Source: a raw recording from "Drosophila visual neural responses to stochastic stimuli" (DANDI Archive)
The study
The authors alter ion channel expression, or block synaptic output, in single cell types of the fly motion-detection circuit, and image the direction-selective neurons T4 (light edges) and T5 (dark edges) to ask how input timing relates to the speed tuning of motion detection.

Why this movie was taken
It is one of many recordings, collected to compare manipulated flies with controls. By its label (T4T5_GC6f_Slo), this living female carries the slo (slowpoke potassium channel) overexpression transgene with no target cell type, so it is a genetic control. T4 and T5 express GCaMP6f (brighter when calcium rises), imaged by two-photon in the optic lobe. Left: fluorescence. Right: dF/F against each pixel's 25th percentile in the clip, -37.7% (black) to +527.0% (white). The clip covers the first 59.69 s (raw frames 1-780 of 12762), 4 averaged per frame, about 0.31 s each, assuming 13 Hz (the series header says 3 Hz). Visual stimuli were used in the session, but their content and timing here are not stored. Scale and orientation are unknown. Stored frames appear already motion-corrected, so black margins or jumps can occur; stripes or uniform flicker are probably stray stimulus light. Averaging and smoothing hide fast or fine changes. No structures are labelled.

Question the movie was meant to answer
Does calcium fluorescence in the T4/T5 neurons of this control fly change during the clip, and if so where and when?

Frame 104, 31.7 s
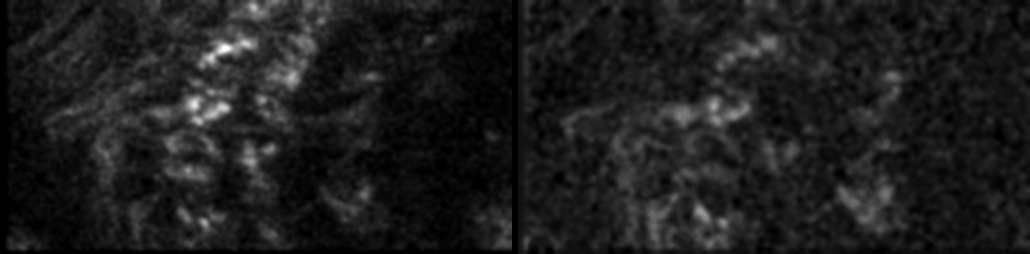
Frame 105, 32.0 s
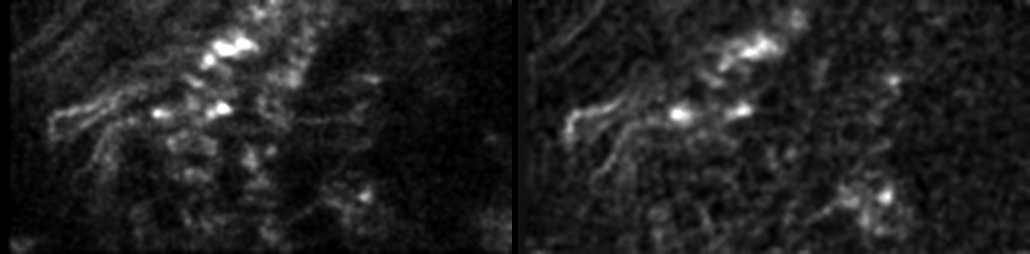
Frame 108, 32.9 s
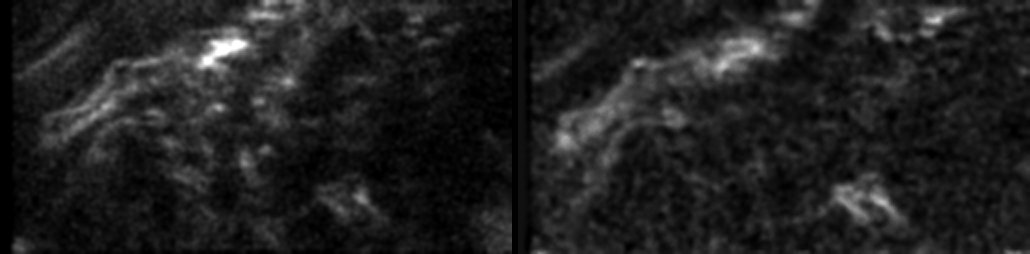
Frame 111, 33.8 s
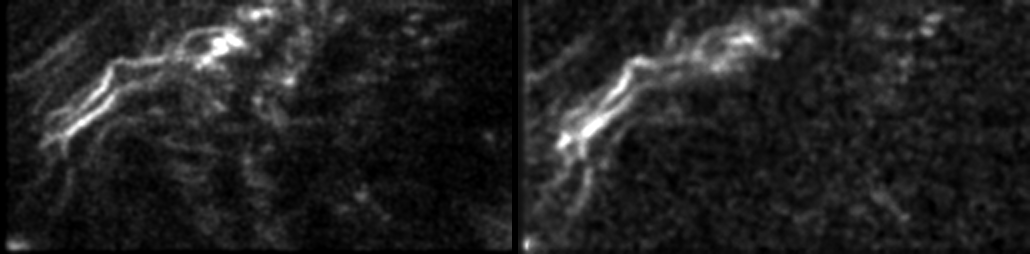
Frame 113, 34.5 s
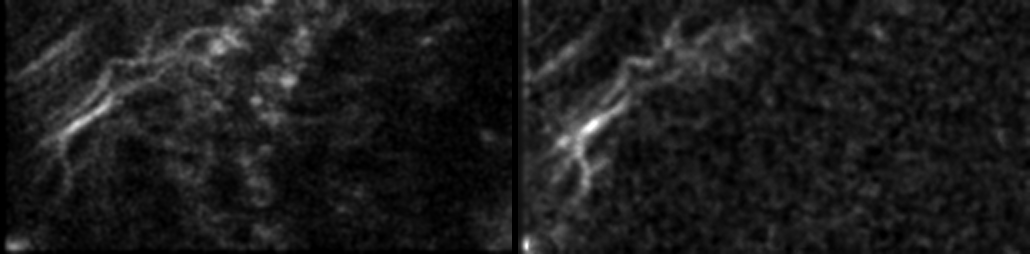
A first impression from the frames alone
Recruitment appears to travel the same way along two separate neuropils in the second and third episodes. Seen: in the third episode, activity begins in looped fragments at one end of the band (55.7-56.0 s). It then reaches the compact spots partway along (56.3 s), the strand farther along (56.6-56.9 s) and finally the strand's extension at the opposite field edge (57.2-57.8 s). The distant neuropil follows a similar course: a patch at the matching end (56.0 s), a spot or strand midway (56.9-57.2 s), then curved fragments at the opposite end (57.8-58.2 s). The second episode shows a compressed, less clean version: ring-side fragments, spots and distant patch at 31.7-32.0 s, strand from 32.0 s, opposite-end distant fragments by 32.9 s. Established: T4/T5 are retinotopic, and each cell has arbours in two neuropils. Inference: one moving edge may sweep the same strip of visual space in both layers, so the frames could hold two aligned maps and the dendrite-to-terminal lag. The notes describe the pieces but not this joint progression.

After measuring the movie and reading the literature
Activity sweeps two fly brain maps together
In two of three bursts in this fly, calcium activity moved along two separate regions of its motion-vision circuit in the same direction; paired sweeps in two other flies reverse direction together, as expected if a moving edge crossed two maps of the same view.

The test that would settle the cause, alignment to a stimulus log, could not be run: none is stored, and there is no structural channel. What follows rests on order and timing.

In two of three strong bursts in this control fly, calcium activity starts at the bottom of the field and climbs, in both the bright patchy band and the dim neuropil to its right. In the third burst the climb from lowest to highest quarter takes four to five frames (1.2-1.5 s), with rank correlations of -0.88 and -0.83, stable across nine analysis settings. The second burst is clear in the band; distally it is a two-step jump that one looser measure misses. The same places fire in the same order both times (0.92 band, 0.74 distal). The first burst does not share the order, and a dim event at frames 92-101 climbs in the distal zone alone. Windows without a strong burst reach 0.59 by chance or weak activity, so the distal part of the second burst would not stand alone.

The movie is a single plane, averaged over four raw frames. Averaging blurs order below 0.31 s but would not create a climb lasting over a second, and line scanning within a frame is far too fast to do so. The clip is 780 of 12,762 raw frames, so two of three may not represent the session.

Two other flies give the strongest support. Each shows four sweeps in both regions, two up and then two down. The regions agree in sign in eight of eight, one of which depends on the window chosen. Drift or a spontaneous wave would not be expected to reverse in both regions at nearly the same times in separate animals. Of the other three movies, one shows the sweep in its band only, one is weak and one shows none consistently.

A slow rise and fall of the darkest pixels, probably stray screen light, starts with all three bursts and outlasts them, so it is not scattered GCaMP signal. That bursts follow a light edge, and so T4, is inferred. Which neuropil each region is remains unknown.

So the joint progression is real in the frames counted, and a moving edge crossing two maps is the likely cause (about 88%). A dendrite-to-terminal delay is not supported: the lag varies in sign and size. Retinotopy of these neuropils is established; PMC5582866 is the nearest paper I opened, and only the live paired view adds to it. The source paper could not be opened.

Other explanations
1. Axial motion moving bright structure through focus, about 4%. For: quiet-pixel correlation dips in episodes 2-3. Against: large dF/F in discrete arbors, in-plane shifts of about 1 px SD, the same order on both repeats, and reversal in both regions in two other flies. Not fully excluded: no second channel.

2. Spontaneous wave within the circuit, about 4%. For: no stimulus log; episode 1 is ordered differently. Against: 3 of 3 bursts start with a brightening of the dark pixels, and sweeps come at nearly the same frames in two flies (about 36-41, 74-80, 109-115, 149-154).

3. Chance ordering of a few unrelated patches: about 2% for episode 3, about 10% for the distal zone in episode 2 alone. For: control windows reach |rho| 0.59. Against: repeat correlation 0.74-0.92.

4. Stray-light stripe or scan-order effect, about 1%. Against: signal follows neurite shapes and the climb takes over a second while a raw frame lasts 0.077 s at the stated 13 Hz.

5. Propagation inside cells from one arbor to the other, about 1%. It would give a gradient between regions, not along both.

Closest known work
Nearest opened: PMC5582866. It says the optic-lobe neuropils, lobula plate included, are columnar and retinotopic, and that T4/T5 answer ON/OFF edges. Same: the map and the edge drive. Differs: no passage read shows two neuropils swept together. What is left as new is only the paired sweep seen live in one plane, which this knowledge predicts.

PMC7069908 (review, opened): T4 links medulla layer 10, and T5 the lobula, to the lobula plate; T4 answers ON edges, T5 OFF edges. No paired sweep in the passages read.

PMC5047565 (opened): two-photon maps of T4/T5 terminals in the lobula plate for gratings; one neuropil, static maps.

PMC8371135 (opened): receptive fields of T5 inputs; different cells.

PMC6797552 (not opened, abstract): the anteroposterior axis inverts between medulla and lobula, so same-direction sweeps need not hold for every axis.

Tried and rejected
Region-to-region lag: unstable sign and size. Gradient shared by episode 1: absent. Dark-edge sweep in the main movie at frames 64-80 or 140-156: too few active rows. In-plane shift as cause: small. Scattered GCaMP as the dark-pixel signal: not supported. Control windows: the main movie reaches |rho| 0.59. In rec_15982953 some control windows reach about -0.7, but with slopes of -0.001 to -0.003 frame/px, far below its sweeps; one 7-row window has rho -0.33 with a steep slope of -0.064. rec_15983374 and rec_15982590 give mixed signs, with control windows as large as their sweep windows. Not run: stimulus log, structural channel, other repeats in the remaining 11,982 raw frames.

